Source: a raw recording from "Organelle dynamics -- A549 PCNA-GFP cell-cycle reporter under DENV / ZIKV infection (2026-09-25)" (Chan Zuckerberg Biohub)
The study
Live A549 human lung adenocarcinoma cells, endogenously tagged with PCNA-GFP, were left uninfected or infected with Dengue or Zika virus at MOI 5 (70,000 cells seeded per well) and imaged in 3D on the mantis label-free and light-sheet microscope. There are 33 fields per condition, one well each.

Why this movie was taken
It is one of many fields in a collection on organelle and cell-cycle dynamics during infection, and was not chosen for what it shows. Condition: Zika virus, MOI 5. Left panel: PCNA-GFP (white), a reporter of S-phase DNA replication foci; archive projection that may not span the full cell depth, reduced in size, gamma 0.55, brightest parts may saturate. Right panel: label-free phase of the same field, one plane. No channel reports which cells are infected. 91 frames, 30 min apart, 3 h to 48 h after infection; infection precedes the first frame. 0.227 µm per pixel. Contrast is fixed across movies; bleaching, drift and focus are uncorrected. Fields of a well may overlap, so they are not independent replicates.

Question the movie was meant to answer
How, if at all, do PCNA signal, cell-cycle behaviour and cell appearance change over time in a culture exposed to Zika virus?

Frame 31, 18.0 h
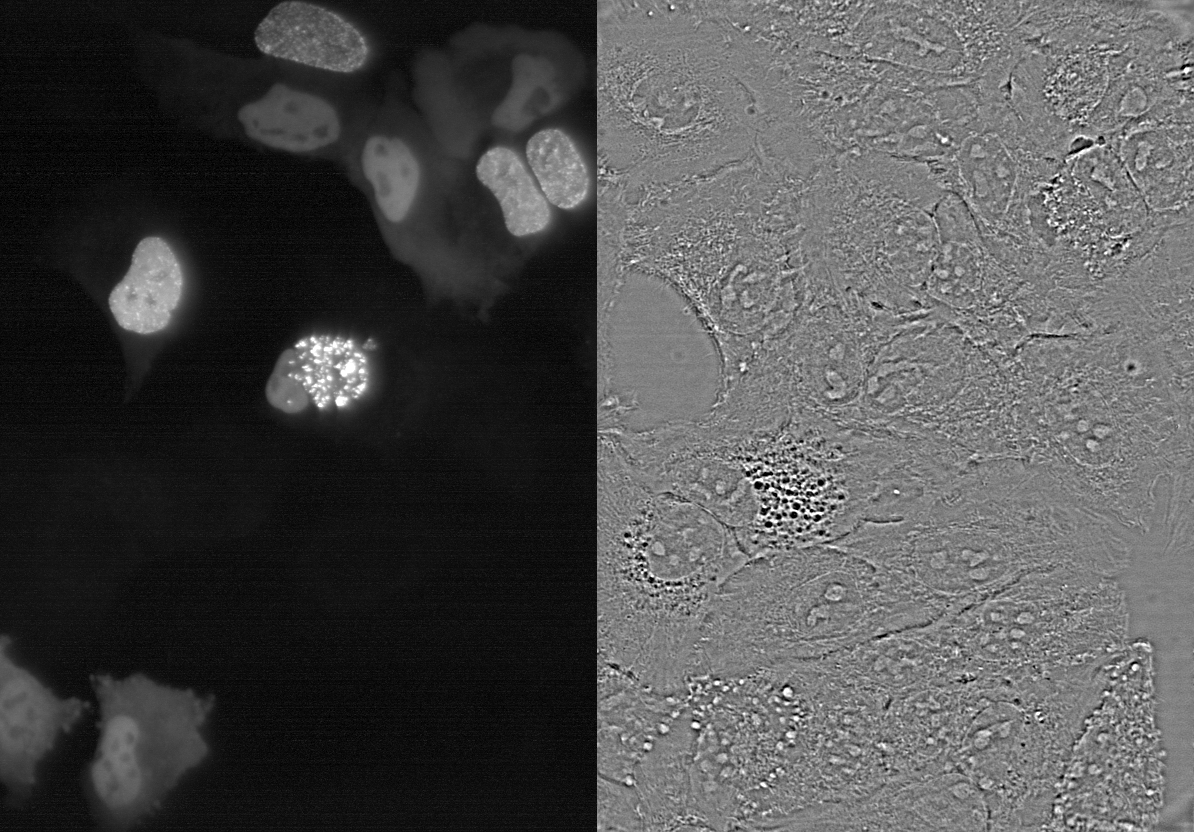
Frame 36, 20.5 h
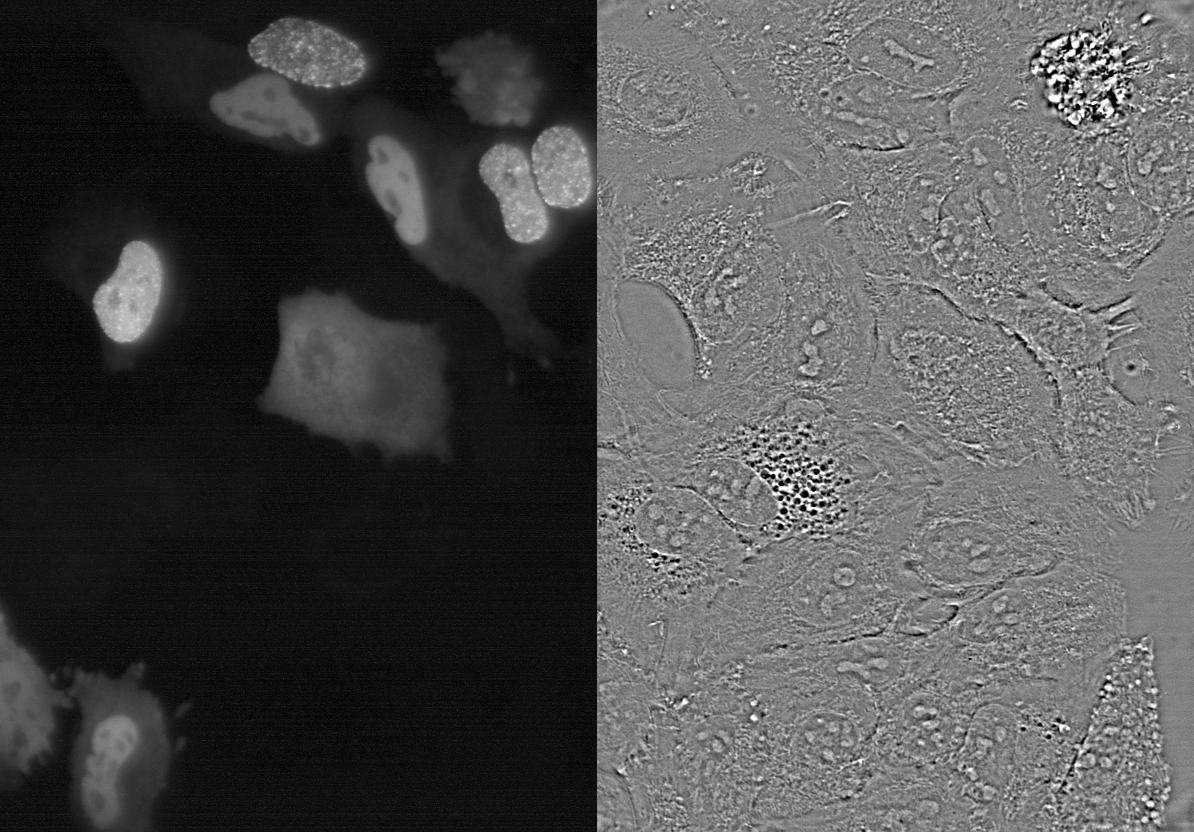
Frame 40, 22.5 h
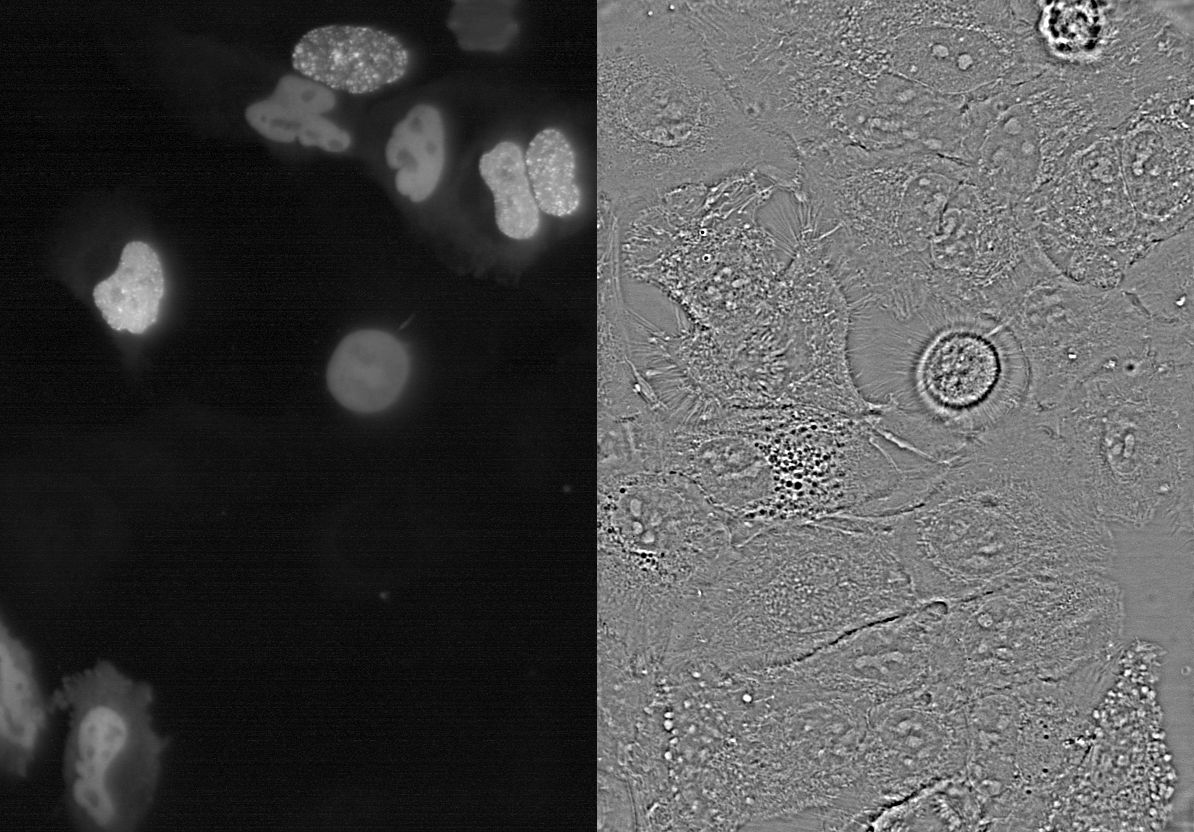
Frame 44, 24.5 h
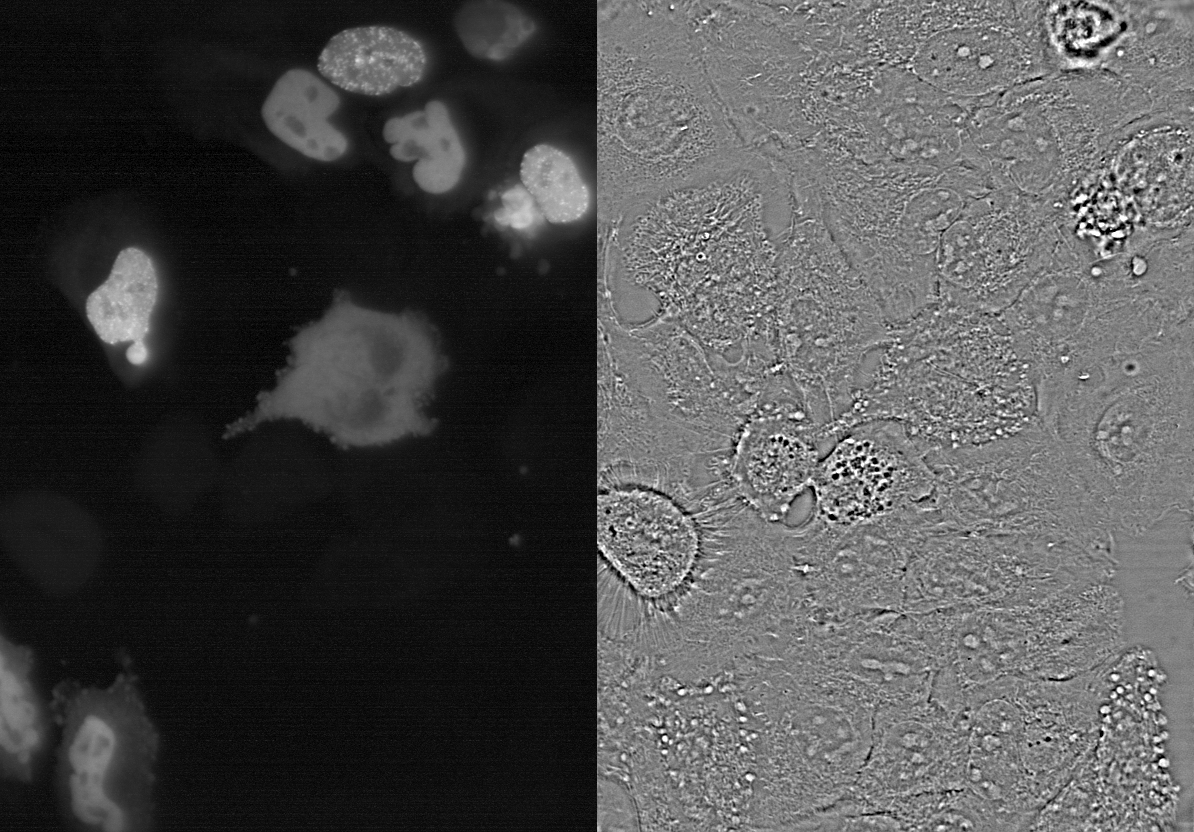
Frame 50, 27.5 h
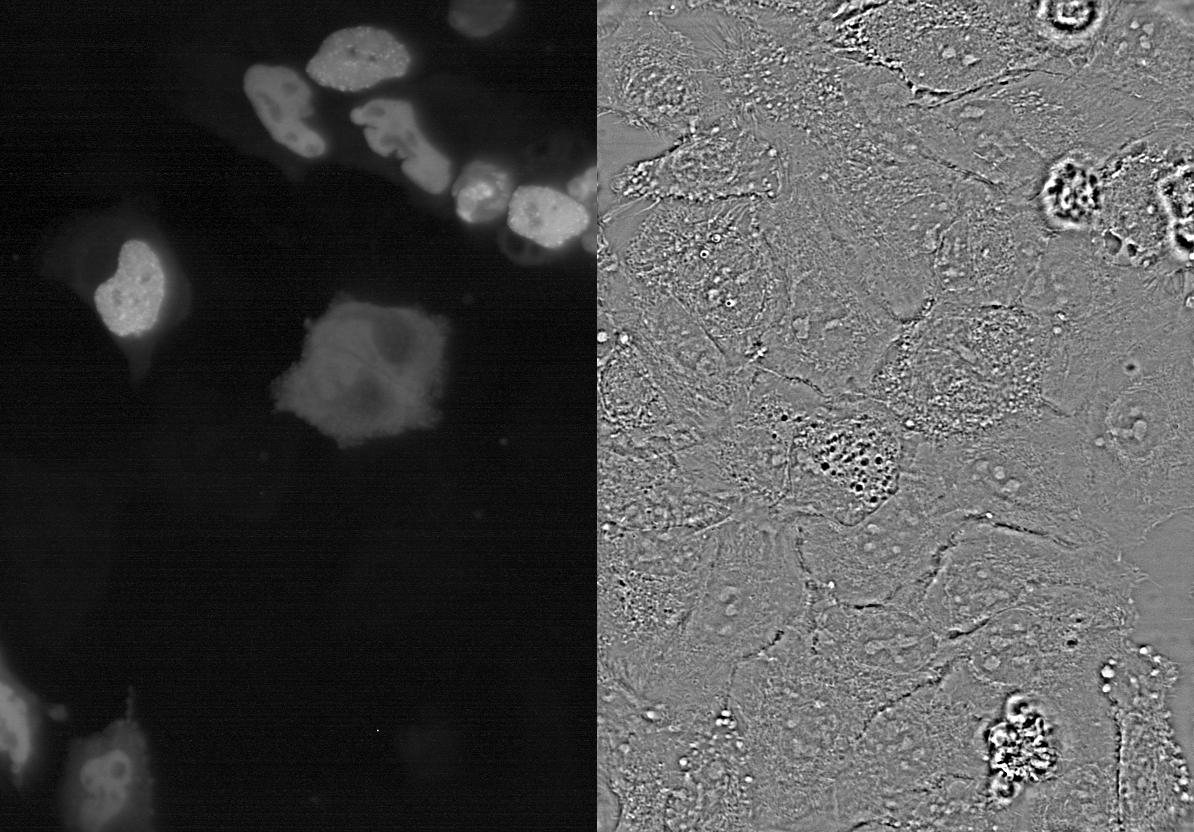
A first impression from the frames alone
A PCNA-poor perinuclear zone may form before mitosis and be shared between both daughters. Seen in frames: at 19.5 h the nucleus is kidney-shaped around a deep concavity. At 20.5 h the spread cell shows more than one PCNA-poor patch. After division both daughters carry a similar oval zone on the same side of the cell, distinct by 24.5 h. Established: Zika replication compartments sit beside the nucleus and can accompany bent nuclei. Inference: a pre-existing compartment disperses and reforms in both daughters, so division could transmit infection without virus entry. The 20.5 h patches may instead be chromatin or nuclear remnants.

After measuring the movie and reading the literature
Both daughters gain a dark zone after division
In a Zika-exposed culture, both daughters of one dividing lung cancer cell show, within about an hour, a compact patch beside the nucleus that lacks the green replication protein; it may be the virus's membrane factory, but nothing here identifies it or shows that it was handed down from the mother.

Nothing in this movie marks virus, ER or infection, so what the zone is and whether it was inherited cannot be tested here. What can be tested is whether it is there and when.

A PCNA-GFP cell in the Zika well divides at about 23 h, and both daughters then carry an oval PCNA-poor area on the same side. The minimum falls from about 0.75 of the interior median at 23.0 h to 0.52 at 24.0 h and stays near 0.5 for hours, without saturation. The 23.0 h ovals are probably new nucleus plus zone; the nuclear part then fills with PCNA.

The claim of a zone before mitosis is weak. The concavity at 19.5 h is a cleft between a nuclear lobe and the main body. At 20.5 h one patch fits condensing chromatin. The other is a shallow dip in one frame, about 19 µm from the cleft; uneven thickness, incomplete spreading of PCNA or the limited depth of the projection could produce it.

A second cell in the movie rounds at 14.5 h. An hour later one daughter has a dark ring round its nucleus, which becomes one-sided over a granular phase disc while the nucleus bends into a crescent. Its sister could not be scored.

The counts limit the claim. Both daughters acquire an early zone in 1 of 7 Zika-well divisions, at least one daughter in 2 of 7; five show none, and 0 of 3 control divisions do. These numbers do not separate the conditions. One-sided zones, whatever their timing, occur in at least 6 cells over 3 Zika movies of the same well, and no lasting equivalent was seen in two control movies or one dengue movie. Scoring was by eye, and shallow Zika zones overlap control dips in depth. Some Zika zones lie in cells hours from division, so the zone is not tied to mitosis.

The likeliest reading (inference, about 65%) is a membrane-packed Zika replication compartment that excludes soluble PCNA. In A549, Zika replication vesicles are known to shift from a symmetric perinuclear distribution to one side of the nucleus (PMC13288479), and Zika condenses ER into a viroplasm (PMC8699624). Ordinary post-mitotic organelle clustering is the main rival.

What is left as possibly new is only the speed and pairing in one division, which hints that the mother was already infected. No paper following this through mitosis was found. Inheritance and fresh assembly from dispersed ER fit equally well; an ER and dsRNA or NS3 reporter followed through mitosis would decide.

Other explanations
1. Ordinary post-mitotic clustering of ER, Golgi and organelles (about 25%). For: timing straight after division, granular phase, control dimming (C_2_0295 frame 60, depth 0.23, and frame 86, depth 0.29). Against: no lasting compact zone or progressive bending in the 3 control divisions viewed.
2. The dark ovals are nuclei with slow PCNA re-import (about 10% for the lasting zones; partly true at frames 41-42). For: a dark oval also appears in a new daughter of C_4_0301 at frame 48 and gives way to a bright nucleus at frame 49. Against: a brighter body lies beside the zone at frames 58-62; nucleus and zone are plainly separate in the second case.
3. Stress or damage aggresome (about 10%, overlaps with viral clustering). For: the mother nucleus had a bleb and cleft; Zika clusters in A549 coincide with aggresome markers. Against: the second case had a normal round nucleus at first.
4. Frame 36 only: uneven thickness, or PCNA still spreading from a just-opened nucleus (about 50%). For: shallow, single frame, dimmer lobe. Against: enclosed on all sides and over granular phase texture.
5. Fresh assembly in each daughter from dispersed infected ER: compatible with every frame.

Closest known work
Nearest: PMC13288479 (opened, keyword passages). In A549, Zika and West Nile replication vesicles start symmetric round the nucleus, then cluster on one side at the microtubule-organising centre with aggresome markers. Same: cell type, one-sided perinuclear compartment, ring-to-side sequence. Differs: fixed cells with viral markers; the passages returned do not follow a division. Left as possibly new: only the appearance within an hour of division, in both daughters of one cell.
PMC8699624 (opened, keyword passages): Zika condenses ER into a viroplasm between 12 and 24 h; the few mitotic cells had normal spindles and cytokinesis. The passages do not describe viroplasm partition.
PMC10754076 (opened; abstract): live imaging of flavivirus compartments converging by the nucleus; no match for mitosis, cell division or daughter.
PMC13517270 (opened): Zika NS3 assembles a compartment-like structure by the nucleus; no match for mitosis, daughter or kidney.
PMC7708840 and PMC9640912 (abstracts only): Zika ER matrix; live ER reporter in dengue infection.
PMC3447744 (opening only): kidney-shaped nucleus round the cytomegalovirus assembly compartment.
No paper following a flavivirus compartment through mitosis was found; the search covers titles and abstracts of open papers only.

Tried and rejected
Linking the nuclear cleft to the compartment: rejected, about 19 µm from the frame-36 dip. Seeing the zone in the interphase mother at high gain: inconclusive, faint cytoplasm and glare. Raw detector counts per condition: rejected, because nucleoli and gaps dominate (raw hits 56, 87 and 36 in Zika movies; 45 and 29 in controls; 40 in dengue), so candidates were judged by eye. The detector found the target zones but missed the dim second case. Other results against the reading: control dips of 0.17-0.29, one lasting 8 detections over frames 81-89 between crowded nuclei (0.26), an edge region of 0.37, gaps of 0.44-0.52, and dengue cytoplasmic or gap hits up to 0.55; 5 of 7 Zika divisions without an early zone. Saturation excluded in the target cell. Projection not excluded: it may miss part of the cell depth, so a thin or out-of-range region could look dark. That is a serious concern for the single frame-36 dip, less so for zones that persist for hours and match phase texture. Frames are 30 min apart, so the onset is known only to that step.

